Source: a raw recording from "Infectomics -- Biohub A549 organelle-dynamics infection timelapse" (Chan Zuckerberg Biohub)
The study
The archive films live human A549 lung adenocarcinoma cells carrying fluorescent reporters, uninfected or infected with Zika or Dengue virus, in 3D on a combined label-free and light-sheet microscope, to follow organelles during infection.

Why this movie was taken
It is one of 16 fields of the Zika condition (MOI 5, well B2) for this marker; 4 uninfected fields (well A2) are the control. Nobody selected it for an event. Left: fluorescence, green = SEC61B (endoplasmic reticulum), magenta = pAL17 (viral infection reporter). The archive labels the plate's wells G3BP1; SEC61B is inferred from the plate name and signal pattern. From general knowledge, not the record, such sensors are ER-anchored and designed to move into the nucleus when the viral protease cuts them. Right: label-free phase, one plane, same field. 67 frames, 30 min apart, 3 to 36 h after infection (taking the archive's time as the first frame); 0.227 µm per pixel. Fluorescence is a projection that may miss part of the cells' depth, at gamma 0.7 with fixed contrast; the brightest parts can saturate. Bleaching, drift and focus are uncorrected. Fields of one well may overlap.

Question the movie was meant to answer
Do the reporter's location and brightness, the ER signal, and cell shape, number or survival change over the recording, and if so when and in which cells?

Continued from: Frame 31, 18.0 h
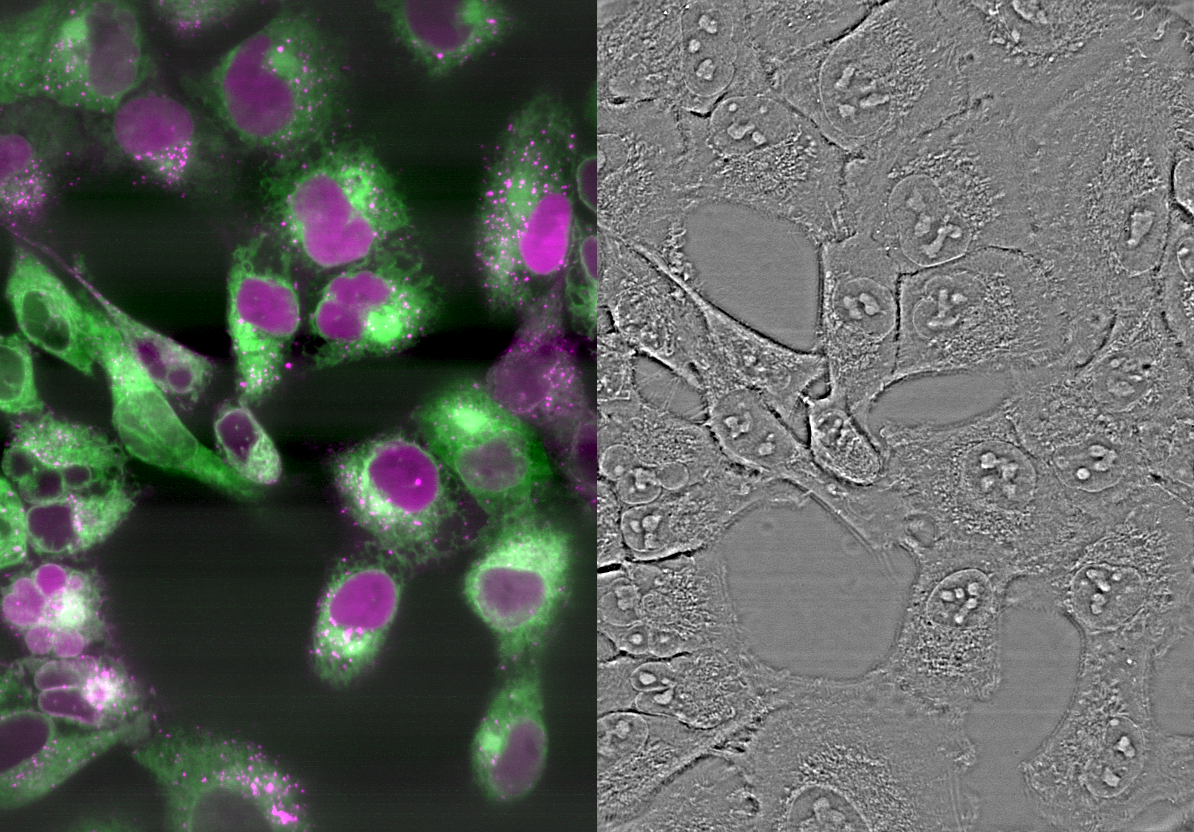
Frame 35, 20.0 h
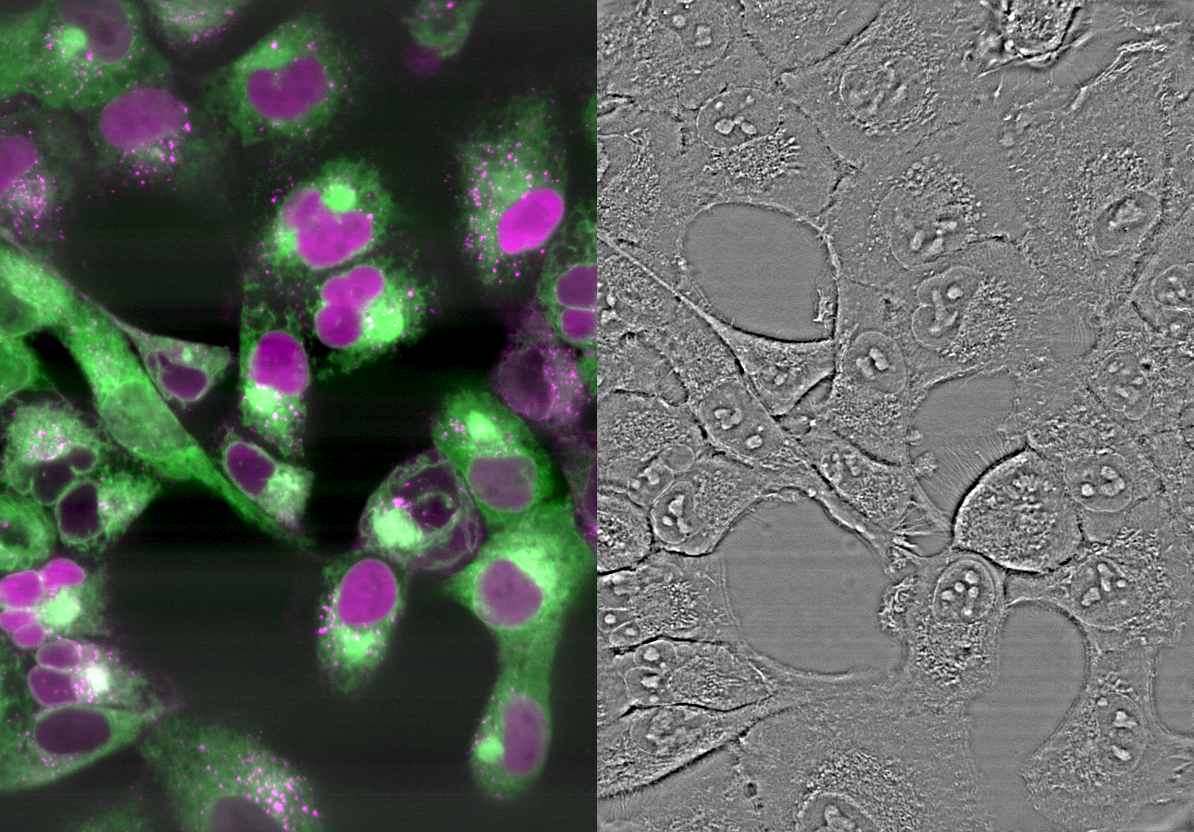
Infected-like remodelling now joins a widespread reporter switch: SEC61B membrane gathers into compact masses beside nuclei, while undivided nuclei hold two to nearly three times the pAL17 they held at 12 to 13 h. In the central trio's largest cell, loose membrane condenses into a rounded body in the nuclear notch, and its lower-right neighbour keeps a dense mass against its lobed nucleus. The third cell, the upper-left cell, several right-hand and lower cells and both fragmented-nucleus daughters show similar foci. Their spread, and the nuclear rise in the same cells, favour Zika replication compartments over incidental centrosome clustering, although SEC61B does not identify viral RNA or protein.

The upper-right candidate keeps its strong nuclear pAL17 as its nucleus broadens, so thickness alone is a weaker explanation and cleavage a likelier one.

ER remodelling does not prevent mitotic entry. The cell below the trio loses nuclear pAL17 between 19.5 and 20.0 h and rounds; layered ER surrounds a probable chromosome zone while its dense SEC61B mass persists at one side. A top-edge cell rounds by 19.0 h, then looks ragged by 20.0 h; it may be dividing or dying.

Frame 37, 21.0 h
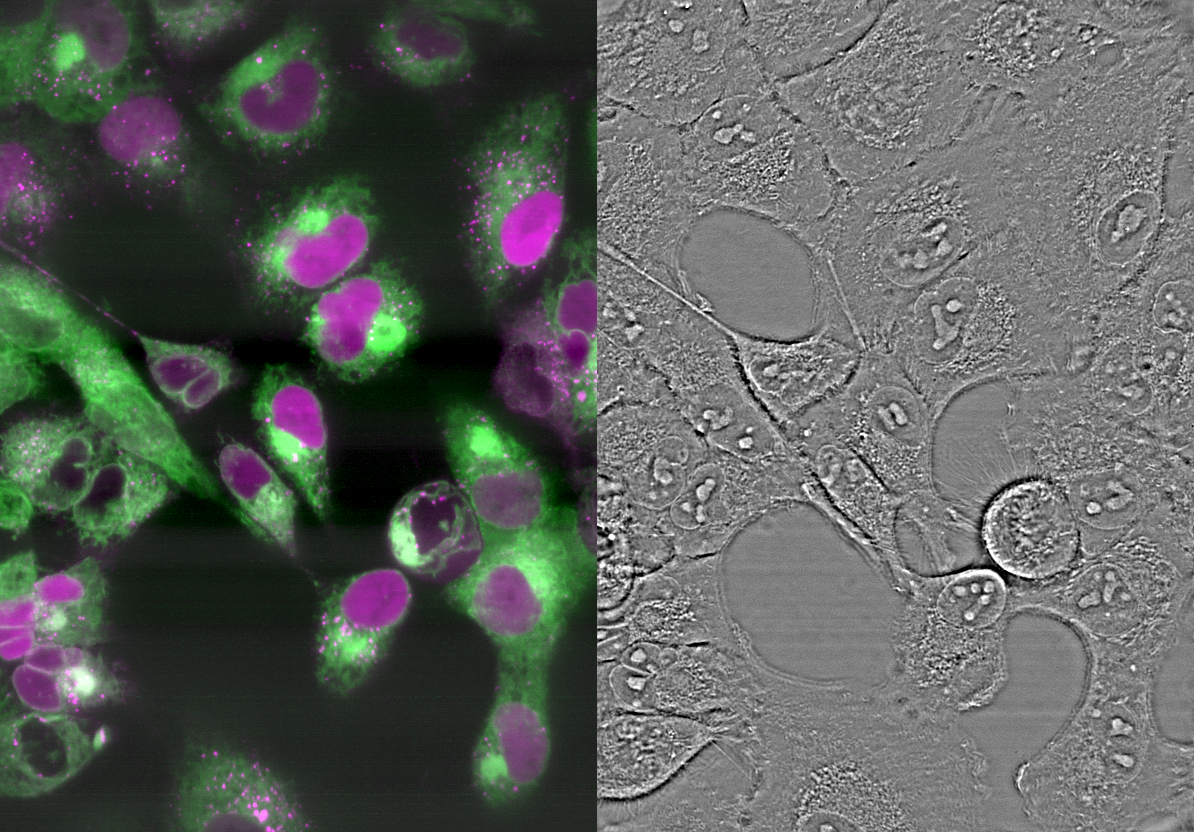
The cell below the trio carries its remodelled ER into full mitotic rounding. It is still undivided about an hour after losing its nuclear pAL17, no longer than some earlier divisions here took. Its dense SEC61B mass is pushed into a crescent against the cortex, so the remodelled membrane survives rounding and will probably be inherited, perhaps unequally. Other cells keep cycling: below the fragmented-nucleus pair, a cell loses nuclear pAL17 only between 20.5 and 21.0 h and gains an irregular exclusion zone, as at mitotic entry. A rounded left-edge cell has probably divided.

The ragged top-edge cell was not dying: it has re-spread with a pAL17-containing nucleus, so it probably divided.

The ER masses are dynamic. In the trio, the largest cell's nucleus smooths from notched to bean-shaped as its mass loosens, so indentation is reversible, and the upper fragmented-nucleus daughter's bright focus shrinks. The lower-right cell's mass instead becomes compact with a dimmer core, perhaps membrane around a SEC61B-poor organelle or replication site. The third cell retracts and narrows, but its nuclear pAL17 had already doubled before this, so thickness is not the whole cause. The upper-right candidate stays strongly nuclear.

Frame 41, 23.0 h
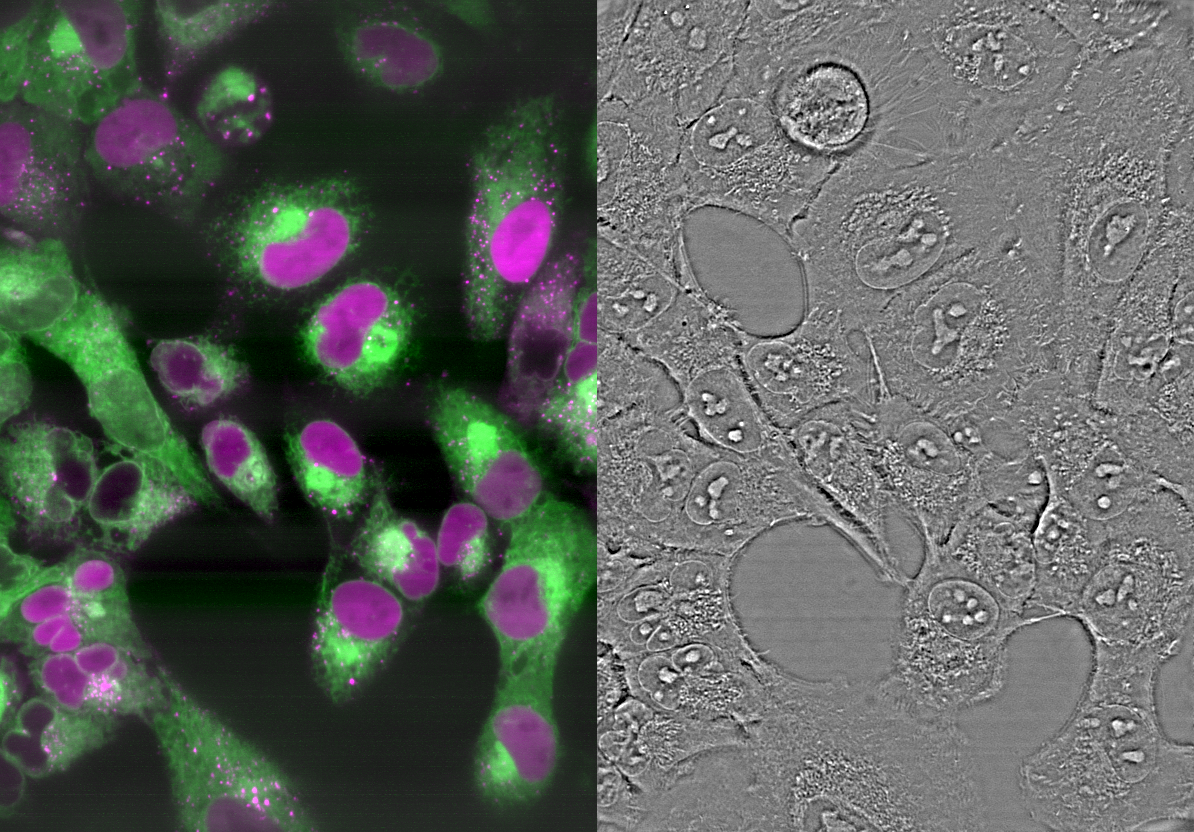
Remodelled ER passes unequally through mitosis. The cell below the trio divides by 21.5 h, 1.5 to 2 h after losing nuclear pAL17, within the range seen here. One daughter takes most of the SEC61B mass and by 23.0 h packs it against a lobed, pAL17-filled nucleus; its sister has a smaller mass. If these are replication compartments, division hands the daughters unequal viral loads, though SEC61B alone cannot show that.

The cell below the fragmented-nucleus pair also divides, leaving several pAL17-poor, rim-bound compartments, so fragmentation recurs. The kidney-nucleus cell above the trio loses its nuclear signal by 21.5 h, rounds on retraction fibres and remains undivided at 23.0 h; mitosis is likeliest, but its fate is open.

In the trio, the lower-right cell's ring-like mass persists around its dim core, and the third cell's mass becomes rounder. The upper-right candidate stays strongly nuclear, and no cell visibly dies.

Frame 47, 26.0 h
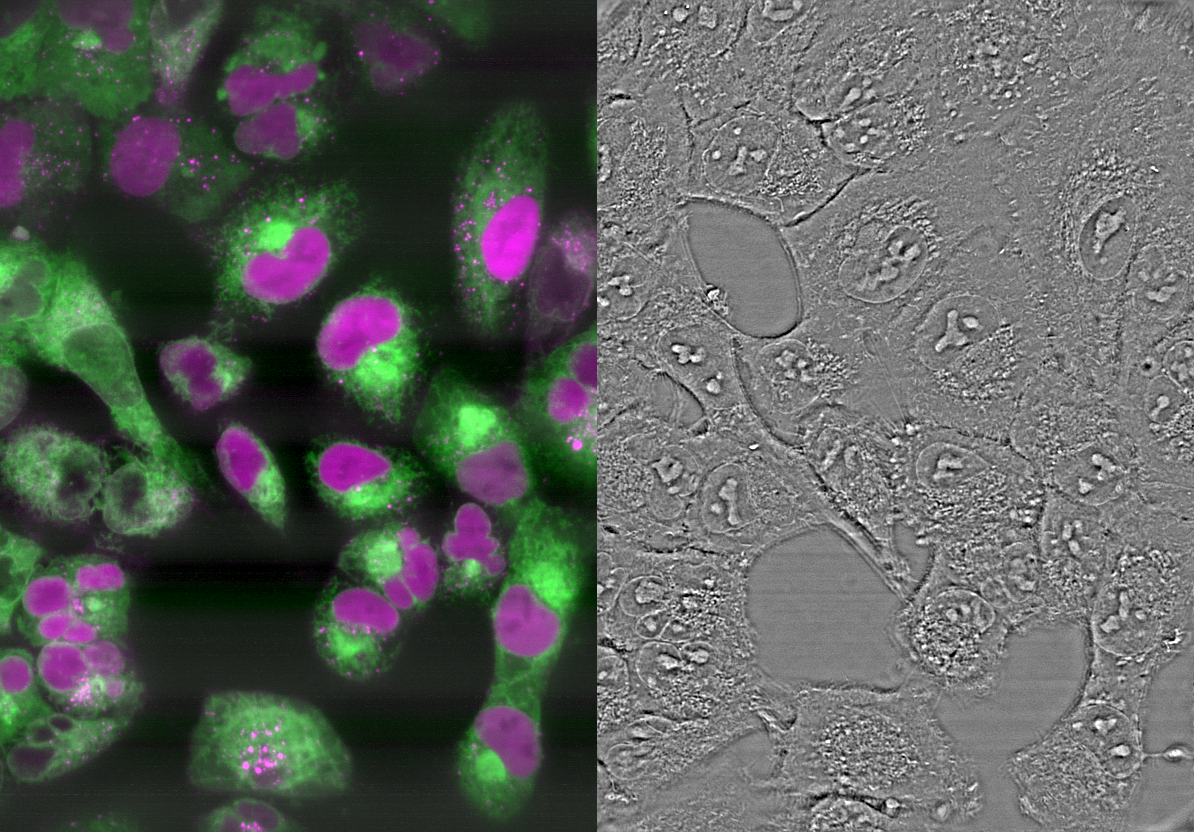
The virus-exposed cells keep dividing, and remodelled ER is again shared unequally. The cell above the trio was indeed in mitosis. It splits by 23.5 h, its upper daughter keeping most of the SEC61B mass, and by 26.0 h both daughters hold pAL17-filled, lobed nuclei. The long lower cell retracts, rounds by 25.0 h and divides by 25.5 h. Its upper daughter re-spreads around clustered pAL17 puncta with only a small, faint nucleus showing beneath them at 26.0 h, probably because the nucleus is still expanding or lies partly outside the captured depth.

Lobing also deepens without division. Below the trio, the sister with the smaller SEC61B mass changes from an oval to a clover-shaped nucleus by 24.5 h. Pressure from membrane, cytoskeletal pulling or weak re-formation after mitosis could do this.

In the trio, the largest nucleus notches again around a compact SEC61B mass. The lower-right nucleus smooths while its ring loosens into broad ER, so that ring was only a passing arrangement. The upper-right candidate stays strongly nuclear, and no cell visibly dies.

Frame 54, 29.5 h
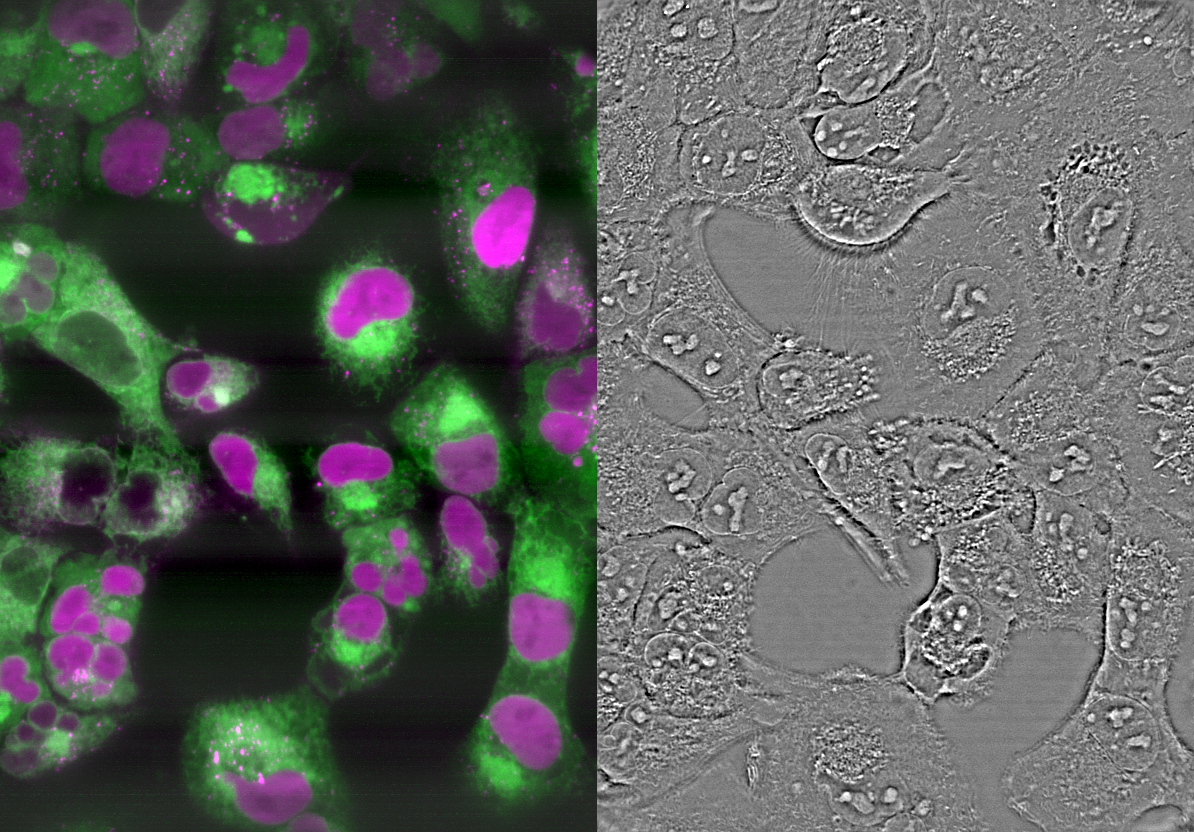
The central trio's largest cell probably enters mitosis while carrying its compact SEC61B mass. At 28.5 h its nucleus still holds pAL17. By 29.0 h pAL17 fills the whole cell body, the nuclear rim is gone, and the reticular ER has drawn into beads around a central zone while the mass survives. The cell pulls in and is lens-shaped on retraction fibres by 29.5 h. Release of nuclear pAL17 followed by rounding has begun every division here. The beaded ER is unusual, so early death is not excluded, though retained pAL17 argues against an open plasma membrane.

Vacuolation is the new damage. Below the trio, a cell that has not divided since the recording began contracts and gains dark, membrane-lined spaces, perhaps swollen ER vacuoles, beside its SEC61B mass and intact pAL17-filled nucleus. Small dark spaces also appear around the upper-right candidate.

Nuclei keep breaking into lobes. The neighbouring daughter that inherited more SEC61B now has several rounded compartments as its mass disperses, and so does the upper daughter of the 16 h division. The third trio cell, by contrast, keeps one smooth elongated nucleus. The upper daughter of the 25.5 h division shows a lobed nucleus beside its puncta. The upper-right candidate stays strongly nuclear.

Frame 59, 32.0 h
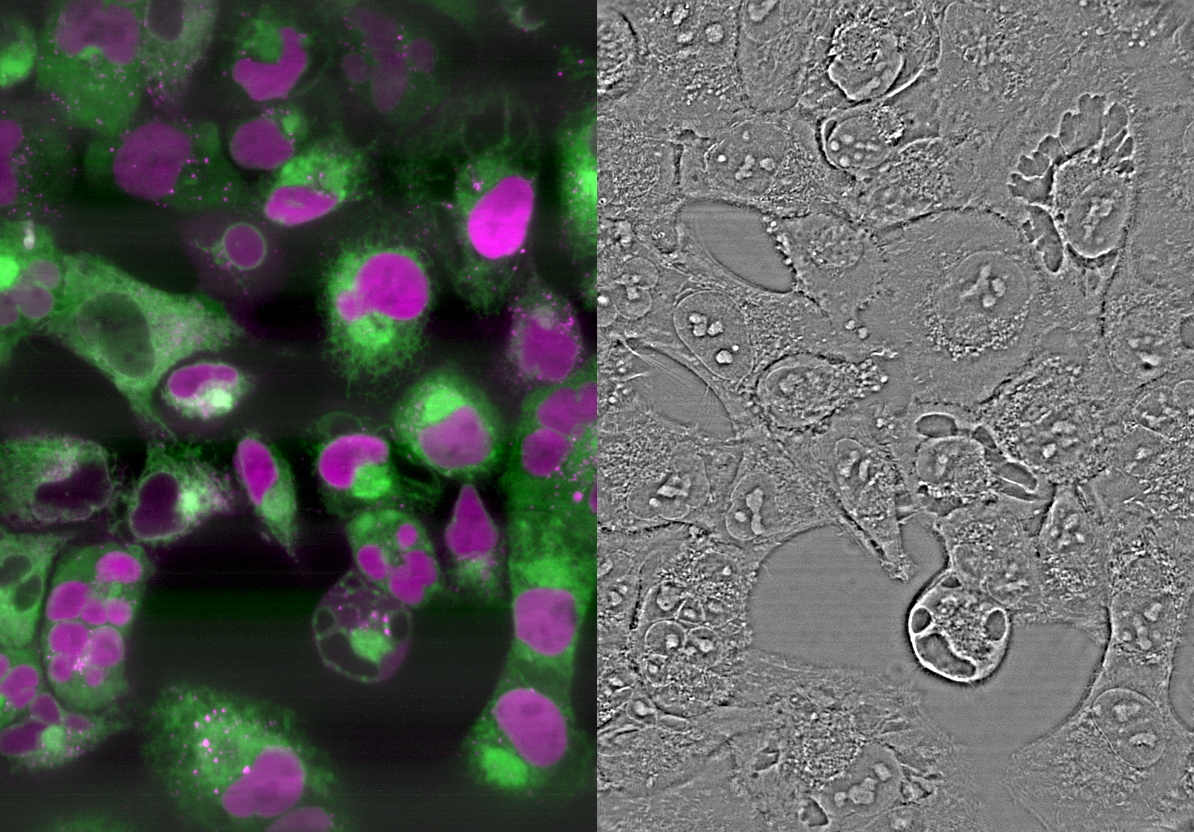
The trio's largest cell completes mitosis with its remodelled ER aboard. It rounds by 30.0 h and separates by 31.0 h, very unequally: one daughter keeps almost all the SEC61B mass, while its sister spreads as a SEC61B-poor body. Both rebuild rimmed nuclei that fill with pAL17 by 32.0 h. If the mass is a replication compartment, viral load was split just as unevenly.

Vacuolation is the stronger sign of damage. Below the trio, the undivided cell with swelling spaces keeps its nucleus until 31.0 h, loses it by 31.5 h and is round by 32.0 h, with large SEC61B-lined vacuoles crowding the remaining mass. It has not divided since the recording began, so this could be mitotic entry by a damaged cell or the start of death. Similar spaces enlarge around the upper-right candidate and the third trio cell, faintly outlined by SEC61B, while both nuclei stay intact. Zika is known to cause ER-derived, paraptosis-like vacuolation in other cells (PMC6971992), which probably explains this.

Remodelling also begins late in one cell. Of the daughters born at about 11 h, both with pAL17-poor nuclei, one gathers a compact SEC61B mass beside its nucleus from about 31 h and the other does not, so infection may advance differently in sisters.

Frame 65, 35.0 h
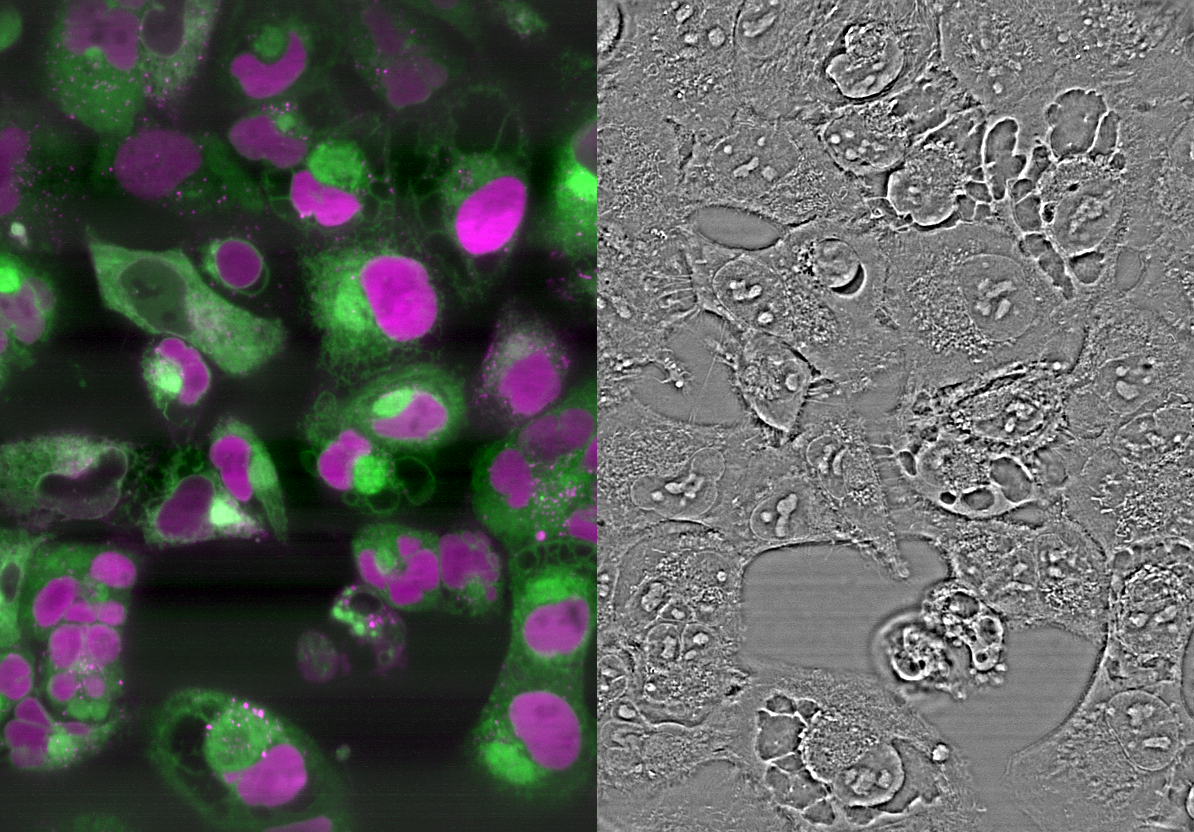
The round vacuolated cell below the trio finally comes apart, but this is not clearly a death. For about 3 h it stays round without a nucleus, longer than the earlier mitoses, while its large vacuoles give way to smaller ones. Between 34.5 and 35.0 h it separates into two ragged, blebbing groups: one holds SEC61B pieces and vacuoles, the other faint pAL17. Earlier cells also blebbed as they split, so a delayed division is plausible. Apoptotic break-up or paraptosis-like failure remains possible.

Vacuolation spreads among cells that keep their nuclei. Vacuoles appear in the bottom cell with clustered pAL17 puncta by 33.5 h and around the daughter that took the trio's SEC61B mass, and they persist around the upper-right candidate. Thin SEC61B outlines in several cells suggest swollen ER. The candidate stays strongly nuclear, so a bright reporter does not mean imminent death.

A late reporter switch follows the late ER mass. In the 11 h daughter that gathered SEC61B, nuclear pAL17 about doubles between 32 and 35 h, while its sister stays reporter-poor with spread ER. Nuclear lobing proceeds without division: the wedge-shaped nucleus above the round cell becomes lobed from 33.0 h. No other mitosis is clear, perhaps because damage slows cycling.

